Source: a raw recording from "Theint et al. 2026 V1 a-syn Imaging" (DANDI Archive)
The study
Lewy body dementias involve alpha-synuclein aggregates in cortical neurons and impaired visual perception. Thy1-jRGECO1a mice were injected in primary visual cortex (V1) with alpha-synuclein pre-formed fibrils, which seed aggregates, or a control solution, then imaged awake through a cranial window over the following months.

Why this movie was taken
It is one of many recordings made to compare spontaneous and visually evoked activity; it was not chosen for what it shows. Awake head-fixed mouse 122 (male), 7 months after injection, V1 at 200 µm depth; the file does not say which injection it got. Two-photon imaging of jRGECO1a, a red calcium indicator that brightens in neurons and their processes when they fire; it does not report aggregates. Left: fluorescence. Right: dF/F against each pixel's 30th percentile in this clip, black 0% to white +60%, smoothed; faint flickering grain is photon noise, and falls below baseline show as black. By protocol, gratings in one of 8 directions were shown to the opposite eye for 1 s, with 3 s of gray between; onsets and directions are not recorded. Excerpt of 59.6 s, 150 frames, each averaging 4 raw frames (0.4 s); 1.1 µm pixels. Sideways motion was aligned; motion in depth and bleaching were not corrected.

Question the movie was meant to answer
Which structures in this field, if any, change in fluorescence during grating viewing, when, and by how much?

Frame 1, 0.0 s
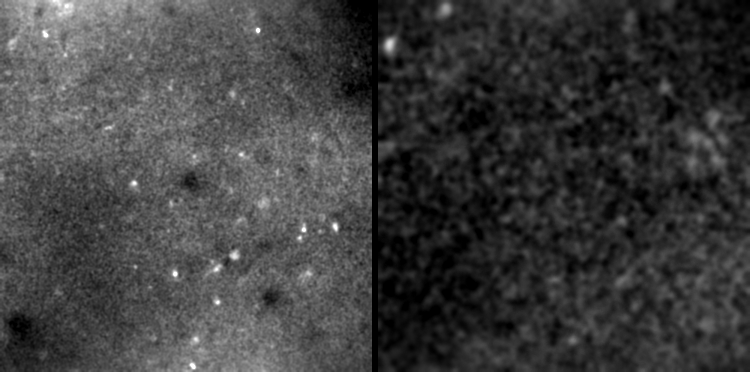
The tissue is upper cortex of V1, probably layer 2/3 at this depth. Its excitatory neurons carry jRGECO1a, and their interwoven dendrites and axons (neuropil) give the diffuse glow. Scattered compact bright profiles are probably small cross-sections of cell bodies or processes, though some could be indicator stored in lysosomes, known for jRGECO1a (PMC4846379), or autofluorescent deposits; steady brightness alone does not mean firing. The round dark gaps lack indicator and are probably vessels cut across.

Normally, a grating drives retinal signals through the thalamus into V1, where orientation-tuned neurons spike. Calcium enters through voltage-gated channels, and the indicator brightens within a fraction of a second, then fades as calcium is cleared, with a half-decay of only 0.11-0.18 s in V1 cells of anaesthetised Thy1-jRGECO1a mice (PMC6181368). Sparse tuned cells should therefore flash individually, while summed input and arousal can lift the neuropil together. The experiment asks whether alpha-synuclein seeding alters such activity, but neither injection type nor stimulus timing is known here.

At this moment the neuropil sits about 8% above its baseline, and about 14% in one lower corner. Baseline here means each point's low-activity level, not silence. Two compact structures near an upper corner, both matching bright profiles in the fluorescence, stand higher, at roughly 35-50%, and may be active.

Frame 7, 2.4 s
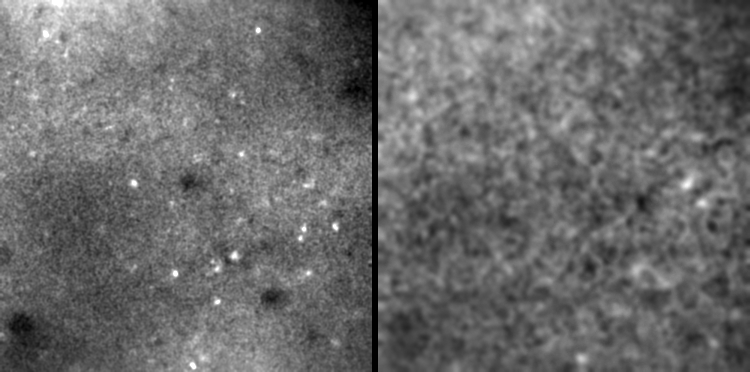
V1 neuropil brightens across the whole field at the end of this interval. It holds about 8-10% above baseline through 1.6 s, reaches 15% at 2.0 s and about 26% at 2.4 s, most in one upper corner (32%) and a little less in the other corners. That spread and speed fit many axons and dendrites loading calcium together, through grating-driven input or an arousal or movement-linked surge; without stimulus timing I cannot choose. Mouse V1 neuropil is known to respond reliably to gratings, with activity shared over at least 200 µm (PMC5519560).

The steady bright profiles gain less: their own light, above the neuropil around them, rises about 10% against 23% in that neuropil. A general optical brightening would raise both alike, so much of the surge probably lies in the neuropil.

One compact profile, on the side opposite the initially bright pair, starts to rise at 1.6 s, ahead of the surge, and reaches about 60% by 2.4 s; local firing is a fair explanation. A neighbour jumps to a similar height only at 2.4 s. The initial corner pair fades to about 15% by 1.2 s, which suits indicator decay, though a focus shift could do the same.

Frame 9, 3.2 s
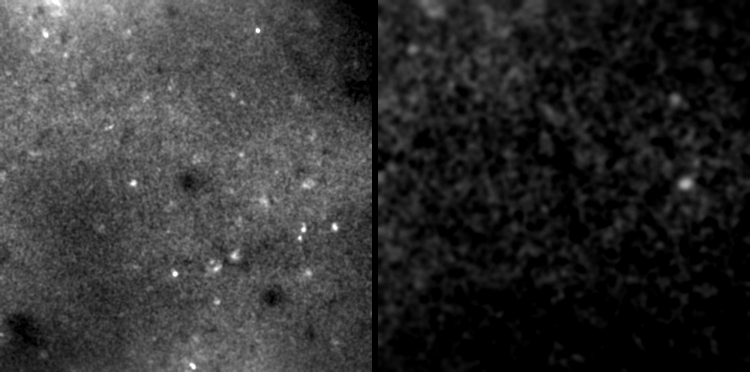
The neuropil surge collapses within about 0.8 s: the V1 processes are still 18% above baseline at 2.8 s, then 3% at 3.2 s and slightly below it in one lower corner. In V1 cells of Thy1-jRGECO1a mice the signal halves in 0.11-0.18 s after a stimulus (PMC6181368), so calcium clearance can remove most of it within 0.4 s. A small first step and a large second one would follow if input faded gradually and then stopped. The slight dip below baseline does not exclude neurons either, because baseline is each point's 30th percentile and includes ongoing activity. Tissue movement and blood-volume change could still add to the fall.

One compact structure stays raised throughout, at about 57% and then 47%, while its neighbour falls from nearly 60% to 25% by 2.8 s. Since the surrounding neuropil has returned to baseline, local firing outlasting the surge is the simplest reading, though a focus shift could keep it bright. The broad episode lasted roughly 1 s, compatible with a grating but equally with brief arousal or movement.

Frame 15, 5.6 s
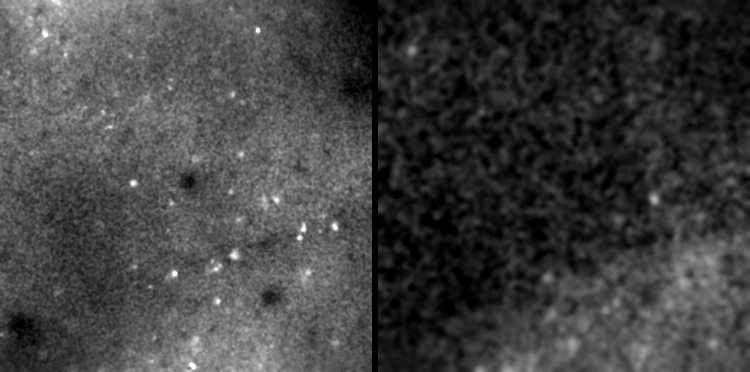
V1 neuropil now brightens regionally: by 5.6 s the processes in one lower corner are up about 23%, while most of the rest stays at 5-11%. A weak, field-wide rise peaks at 8-9% around 4.4-4.8 s and then fades slightly in the upper field; the corner is at 14% by 5.2 s and climbs sharply by 5.6 s. Local axons and dendrites loading calcium together could produce it, from retinotopic visual input for instance.

Its abrupt, oblique edge argues for some caution, because it lies along a dark, probably vascular line. Vessel shading, a change in blood volume or a tilted focus shift could shape such an edge.

Compact profiles act separately from this patch. The one raised at 3.2 s decays over about 0.8 s, while a different one some 35 µm away, in a close pair, rises from about 33% at 4.0 s to 45% at 5.6 s; they are separate structures, so this is not one object moving through focus. Another, in the lower field, builds from 25% at 4.0 s to nearly 60% at 4.4 s and falls to about 30% at 4.8 s. A rise and decay of that shape suits brief local firing.

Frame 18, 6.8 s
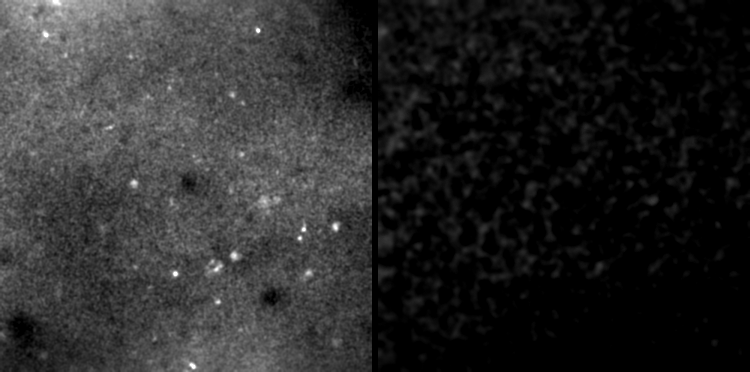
V1 neuropil loses its regional elevation almost at once: the processes that were up 23% in the lower corner fall to about 10% by 6.0 s, close to the 5-9% of the rest of the field. They stay near that level at 6.4 s. By 6.8 s the corner is about 6% below baseline, while the opposite upper side stays slightly above it. With the fast decay reported for Thy1-jRGECO1a mice (PMC6181368), calcium clearance could account for a drop of this size in one 0.4 s step, so retinotopic input to the patch remains possible. The later dip could be input falling below its usual level in that region. A tilted focus shift or blood-volume change would also fit, and nothing here separates them.

The small profile in the close pair stays raised at about 50% at 6.0 s, falls to 26% at 6.4 s and is close to its surroundings by 7 s, while its broader neighbour hardly changes. Because only one member of the pair dims, local firing that decays is at least as good an explanation as movement in depth.

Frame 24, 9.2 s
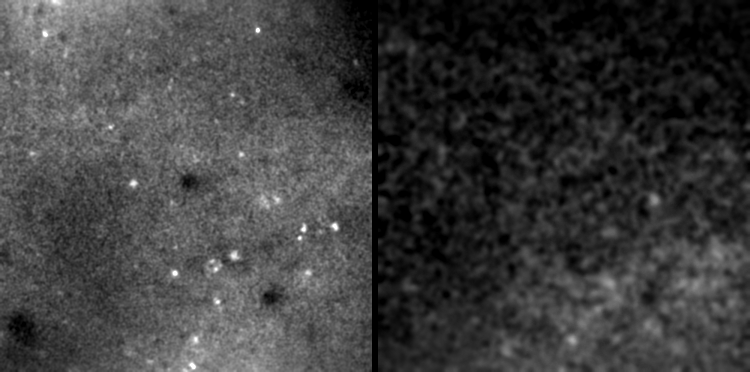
V1 neuropil in the lower corner swings from below to above baseline. Its processes stay about 5-8% below baseline through 7.6 s while those in the upper field climb to roughly 9%. By 8.0 s they match the rest of the field, then rise steadily to 15% at 8.8 s and 19% at 9.2 s as the upper field sinks back to 3-4%. Shared arousal would normally lift both regions together, so these opposing changes point to something regional.

Calcium entering local axons and dendrites, for instance as visual input reaches this part of the V1 map at a different moment from the rest, fits the steady four-step rise. The boundary is again oblique, much like the one at 5.6 s, and outlines first a deficit and then a gain. A fixed boundary is expected of a map region or a vessel's shadow, and also of a tilted focus shift, so it does not decide between them.

The partner in the close pair brightens to about 44% at 8.0 s, weakens at 8.4 s and returns to 35-40% at 8.8-9.2 s. The pair looks like one blob at 7.2 s and two spots later because this partner has lit up beside a neighbour that stays constant; repeated firing is possible.

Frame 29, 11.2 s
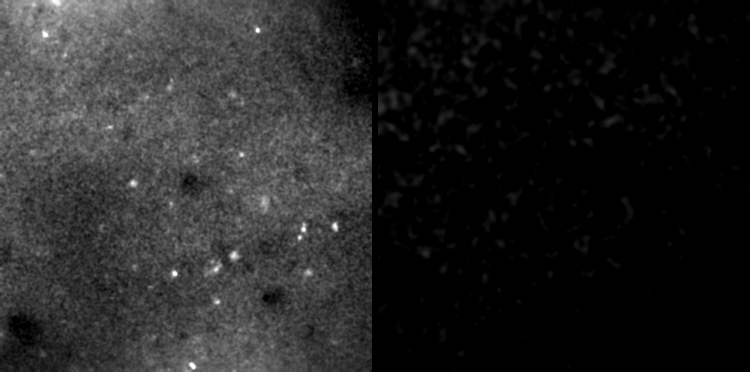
V1 neuropil loses its lower-field elevation within one 0.4 s step: processes up 19% at 9.2 s sit at 5% by 9.6 s. The field then stays almost level through 10.8 s, with no convincing network response, before falling to about 4% below baseline at 11.2 s, most in the lower corner (9%) and least in one upper corner. In Thy1-jRGECO1a mice the indicator decays fast enough for the first drop to be calcium clearance (PMC6181368). The second is a fall of about 10% across the field; reduced ongoing firing could cause it, as could movement in depth or a blood-volume change.

The small profile in the close pair stays raised while the neuropil falls, reaches about 42% at 10.0 s, drops to 16% at 10.4 s and is gone by 10.8 s. Its independence from the neuropil, and its stepwise fade beside an unchanged neighbour, fit local firing followed by indicator decay. Drifting focus cannot be excluded, but would have to spare the neighbour 13 µm away.

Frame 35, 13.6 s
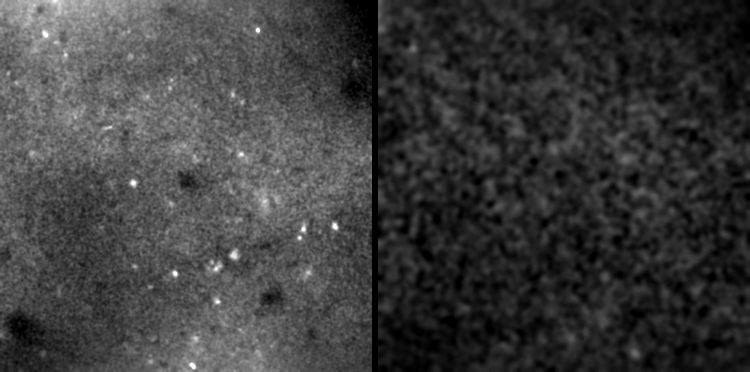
V1 neuropil in the lower field again passes from deficit to gain. The upper-field processes recover to about 6% by 11.6 s while one lower corner stays 9% below baseline behind the familiar oblique edge. The field evens out at 12.0 s, then the lower-corner processes rise to about 9-11% from 12.4 to 13.2 s. By 13.6 s they sink back to 6% as the middle and upper field lift, leaving a fairly even elevation of about 8%.

Lower-field gains now fall near 5.6, 9 and 13 s, close to the 4 s grating cycle. Stimulus-locked calcium entry is therefore a serious possibility, with the lower processes responding earlier in the cycle than the upper ones. Movement or blood flow following each grating could share this rhythm; three cycles without onsets cannot decide.

The close pair's partner reappears at 12.4 s at about 34% and stays at 20-25% through 13.6 s, roughly alongside the lower-field gain. Two faint, compact patches in the upper field also reach about 26% at 12.4 s, one lasting to 12.8 s. They could be locally firing cells, but are barely above noise.

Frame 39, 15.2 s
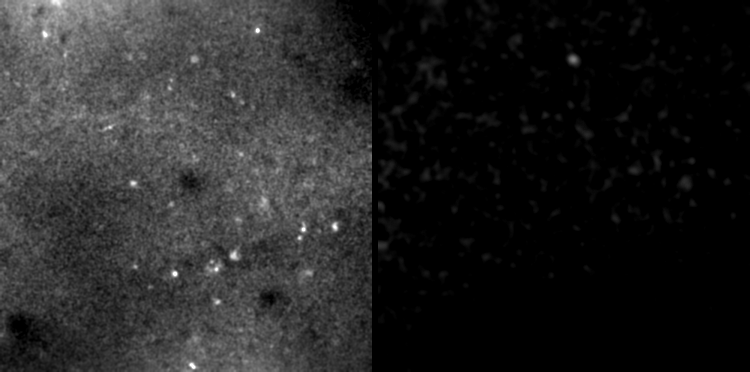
V1 neuropil lifts first in the upper field, to about 15% at 14.0 s, then almost evenly to 10-15% at 14.4 s. It eases to 7% at 14.8 s and falls to about 5% below baseline by 15.2 s, most completely in the lower corner. Calcium entering many axons and dendrites could produce the rise, and rapid clearance after the input stops could produce the fall; movement in depth or blood-volume change are alternatives. Deficits near 3.2, 6.8, 11.2 and 15.2 s recur about every 4 s, and the lower corner is the lowest region each time. That strengthens a link to the grating cycle without showing that the cause is neuronal.

At 15.2 s a round profile, perhaps a small cell body, appears in the upper field, about 30-35% above baseline against the general loss. Firing could do this, but it is seen at a single time point, so it may have moved into focus. A profile beside a lower-field vessel behaves differently: it climbs through 18, 27 and 48% from 14.0 to 14.8 s while the neuropil is already falling, then returns to the level of its surroundings. A build-up of that kind is easier to explain by local firing.

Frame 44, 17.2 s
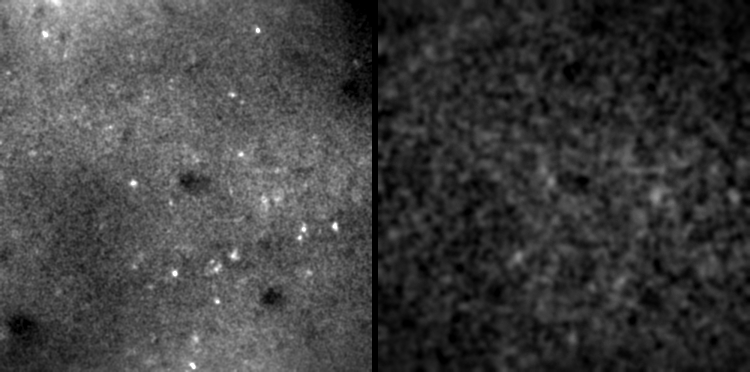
V1 neuropil sinks further before recovering abruptly. At 15.6 and 16.0 s nearly all of it is 10-13% below baseline, the most complete deficit so far. The steady bright profiles share little of this: at 16.0 s their own light, above the surrounding neuropil, is down only about 2%. Dimming by overlying blood or by weaker light would have lowered them as much as the neuropil, so a drop in neuropil calcium is the more likely main cause, with movement in depth possibly adding to it.

By 16.4 s the neuropil is back, with the lower-corner processes up about 10% and the rest at 2-5%. The gain then evens out at 9-12% over most of the field by 17.2 s. A jump of 16% within 0.4 s is well within the reach of synchronous calcium entry, and its timing fits a fourth 4 s cycle, again with the lower processes leading.

The round profile in the upper field has gone by 15.6 s. That is not too fast for this indicator, so both brief firing and passage through focus remain open. The close pair's partner reappears at 16.8 s at about 31% and reaches 35% at 17.2 s, possibly firing.

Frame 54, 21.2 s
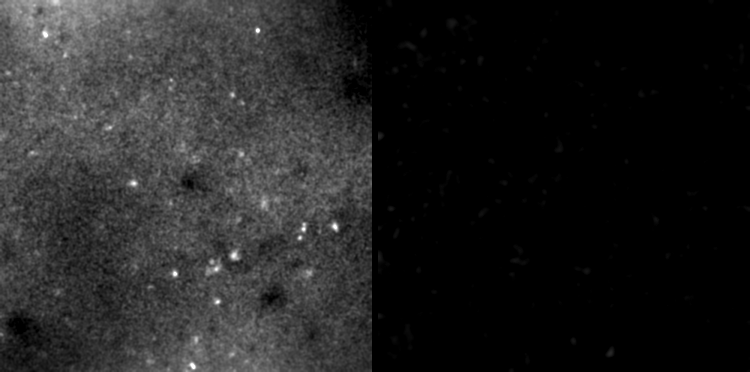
V1 neuropil again passes from deficit to gain behind the same oblique edge, then drops below baseline almost everywhere. Its processes hold a weak, even elevation of about 8% at 18.0 s and begin losing it by 18.4 s, most clearly in the lower field. By 19.2 s one lower corner is 8% below baseline, yet by 20.0 s it is up about 13% while the upper field is at 4-6%. The corner stays up, reaching about 16% at 20.8 s, and then falls with the rest of the field to about 7% below baseline at 21.2 s.

The lower corner has now led the upper field once in each of five successive 4 s cycles, so the regional alternation keeps step with the grating rhythm. Visual input reaching this part of V1 earlier than its neighbour would do that, as would movement or blood flow tied to each grating. The field-wide deficit at 21.2 s comes about half a cycle from the earlier series at 3.2, 6.8, 11.2, 15.2 and 19.2 s, where only small dips occurred before, near 5.2, 9.6, 12.8 and 17.6 s.

The close pair's partner rises to 36% at 20.0 s, weakens at 20.4 s and fades by 21.2 s, following the lower corner's cycle apart from its final peak.

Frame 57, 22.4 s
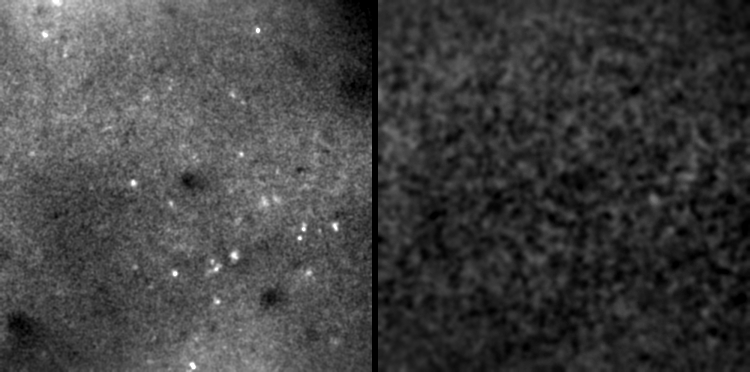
V1 neuropil climbs out of its deficit over about 0.8 s. Axons and dendrites are still about 4% below baseline at 21.6 s, reach 4% above it at 22.0 s and about 10% at 22.4 s, most in one upper corner (13%) and somewhat less in the lower one (8%). Calcium entering many processes together, through visual input or arousal, could produce this rise, including its start, since baseline is not a resting level; movement in depth may add to it. The upper field leads here and no oblique edge shows, unlike the recovery at 16.4 s. The two recoveries fall in different halves of the 4 s cycle: a broad, upper-led rise also came at 2.4, 14.0 and now 22.4 s, about 2.0-2.4 s after each multiple of 4 s. That would fit two responses per cycle with different spatial weights, such as one to grating onset and one to its end, but this is a guess without the stimulus times.

The close pair's partner returns to about 32% at 22.0 s and 29% at 22.4 s as the neuropil still rises. It rises in nearly every cycle, which is compatible with a brief, stimulus-linked response as well as with a recurring focal position.

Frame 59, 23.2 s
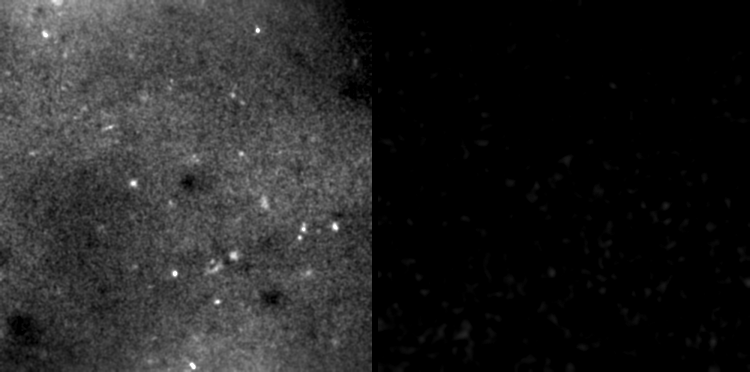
V1 neuropil loses its elevation and drops below baseline in two steps of similar size. Its axons and dendrites ease from about 10% to 3% by 22.8 s, then fall to about 5% below baseline by 23.2 s, most completely in the upper field that had led the recovery. Calcium clearance can work this fast with Thy1-jRGECO1a, so a drop in synchronous input explains the fall without requiring movement, though movement in depth may contribute. The close pair's partner dims with it, from 29% to 3% and then below baseline, while its neighbour remains; the pair therefore looks merged without having moved.

A small patch near the upper-field thin process rises at 22.8 s and fades by 23.2 s. It may be brief firing, but it is too weak to tell from passage through focus.

This deficit returns to the roughly 4 s series, which the one at 19.2 s also fits. The extra deficit at 21.2 s does not argue against locking: it falls near the middle of a cycle, where small dips occurred before. A response with two parts per grating, or movement sharing that rhythm, would give such a pattern.

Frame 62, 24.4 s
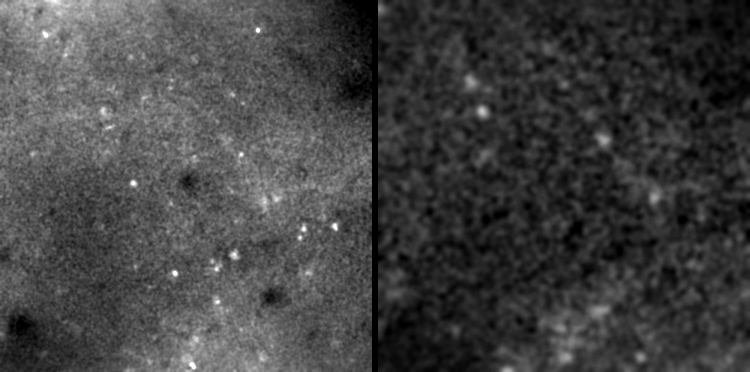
V1 neuropil passes from deficit to gain once more, ending with several compact structures above it. By 23.6 s the upper-field axons and dendrites are back at up to 5% above baseline while one lower corner is 12% below it, behind the oblique edge. The field evens out at 24.0 s, then rises by 24.4 s to about 10%, and 13% in the lower corner. Calcium entry fits this last step, and the sequence repeats that of earlier 4 s cycles; movement or vascular shading tied to the same rhythm is the main alternative.

A round profile beside the thin process, perhaps a small cell body, builds from about 28% at 24.0 s to 51% at 24.4 s. It lies some 115 µm from the one seen at 15.2 s, so it is a different structure, and it was already raised by about 35% at 4.4-4.8 s. The close pair's partner also returns, at 40%, as in earlier cycles, and a third spot between them reaches about 40%. Firing is a reasonable explanation for all three, given a two-step rise or repeated appearance, but a change of focus is not excluded.

Lower-field gains have averaged close to 4 s apart, as the grating schedule would predict.

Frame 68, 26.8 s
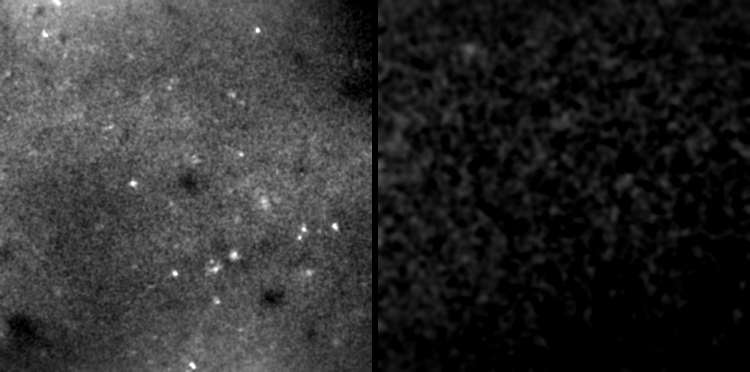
V1 neuropil splits into two regions, evens out, then reverses. The upper-field axons and dendrites fall to about 5% by 24.8 s and to baseline at 25.2 s, while those below the oblique edge stay up 10-12% through 25.6 s. By 26.0-26.4 s the field is nearly level at 3-7%, and by 26.8 s one lower corner is 4% below baseline while the upper field stays slightly above. Sustained local input could feed the lower processes, with the later reversal as the upper field takes its turn in the cycle; tilted tissue movement or vascular shading could look the same.

The round profile beside the thin process fades in steps, from 51% to 31% and then 7% over 0.8 s. That decay is not too fast for somatic calcium with this indicator, so firing remains a good candidate. The close pair's partner flashes to 40% at 25.6 s while its surroundings are only near baseline, so it is not simply carried by the neuropil; that adds some support for local firing. It has faded into its steady neighbour's glow by 26.8 s.

The 26.8 s deficit fits the 4 s series, and the upper-field low at 25.2 s falls in the middle of the cycle like the dip at 21.2 s.

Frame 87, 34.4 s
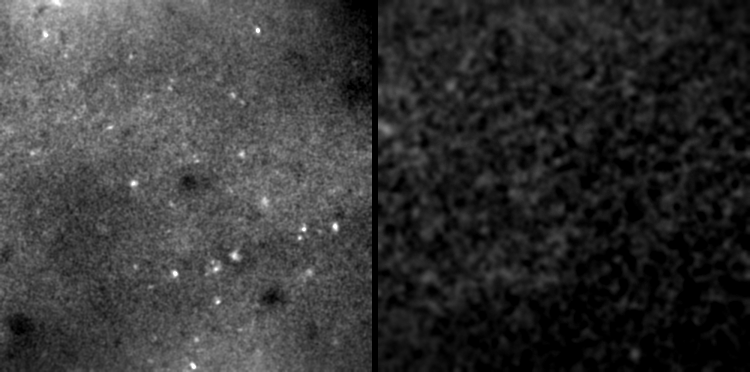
V1 neuropil falls into its deepest deficit so far, recovers, then brightens regionally. It rises briefly to about 9% at 28.4 s, and at 29.2 s is 11-15% below baseline. The steady bright profiles keep almost all of their own light, down only about 2%, so dimming by overlying blood or weaker light would not explain this; reduced calcium in the neuropil fits better, with movement in depth still possible.

An even elevation of about 8% at 30.4 s gives way to another deficit at 31.2 s. By 33.2 s the lower corner is up about 16% behind the familiar oblique edge, and by 34.4 s it is the lowest region. This reversal repeats in each 4 s cycle, as regional visual input or a stimulus-linked movement would.

Compact profiles stand out against weak neuropil. A round, cell-body-like patch reaches about 35% at 28.0 s and 24% at 28.4 s. The close pair's partner rises repeatedly, at 28.8, 32.0 and 33.6 s, to about 30-37%. A lower-field profile reaches roughly 50% at 32.0 s, holds it at 32.4 s and fades by 33 s. These are good firing candidates. The deficit at 27.2 s fits the 4 s series, and those at 29.2 and 31.2 s fall at mid-cycle and at the next turn.

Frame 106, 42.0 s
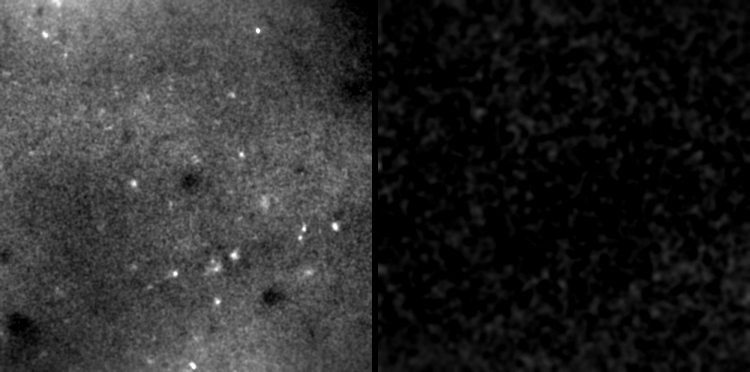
V1 neuropil repeats its seesaw at lower amplitude. By 35.6 s its axons and dendrites are near baseline, with the lower corner 5% below behind the oblique edge. By 36.0-36.8 s that corner is up about 9-13% while the upper field is at 0-5%; by 38.4-38.8 s the pattern has reversed. At 40.4 s most of the field is about 6% below baseline while the lower corner is already above it, and that corner then reaches 15% at 41.2 s. By 42.0 s everything is close to baseline. The corner's lead has recurred in every 4 s cycle so far, which favours regional visual input or something else tied to each grating over irregular drift of the tissue.

One compact, possibly cell-body profile just above the edge is up about 30% at 35.2-35.6 s, stays at 17-25% through 37.2 s as its surroundings reverse, and is lower by 37.6 s. It is the structure that stayed bright at 2.4-3.2 s, and such a long, independent rise suits firing. A lower-field profile reaches about 50% at 36.0 s, as it did at 32.0 s, and the partner in the close pair stays at 27-36% from 36.0 to 37.2 s. At 40.8 s the upper-field thin process itself brightens by about 35%.

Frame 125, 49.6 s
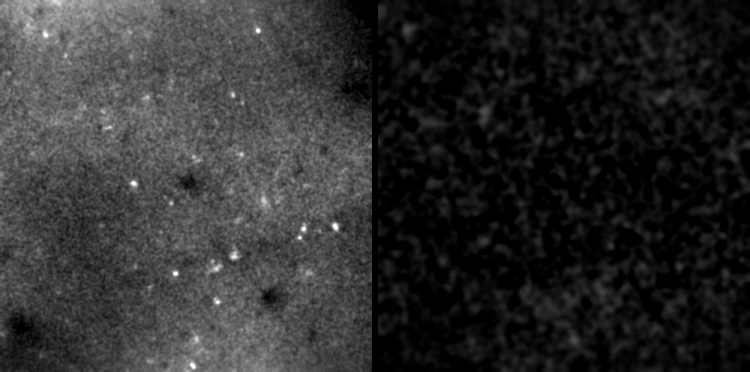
V1 neuropil makes small rises, collapses, and recovers from one side. At 43.2 s its axons and dendrites are up about 8% in the lower corner and near baseline above; by 44.0-44.4 s this has weakened. After a field-wide low at 45.2 s, processes on one side are up 5-8% at 45.6 s while the opposite upper corner is slightly below baseline, and by 46.4 s nearly the whole field is up about 9%.

It then collapses: 11% below baseline at 47.2 s and 17% at 47.6 s, the deepest deficit yet. The steady bright profiles lose only about 4% of their own light at 47.6 s. A general optical dimming would take as much from them as from the neuropil, so a loss of neuropil signal, through reduced activity or a change of depth, fits better. Recovery starts below the edge, at 5% by 48.4 s while the rest is still below baseline, and is weak and even by 49.6 s. This deficit fits the 4 s series, the low at 45.2 s falls at mid-cycle, and the lower corner again leads the recovery.

One compact patch above the edge reaches about 21% at 48.4 s against low surroundings and is near 5% in the adjacent samples. Brief somatic firing is possible, but so is refocusing.

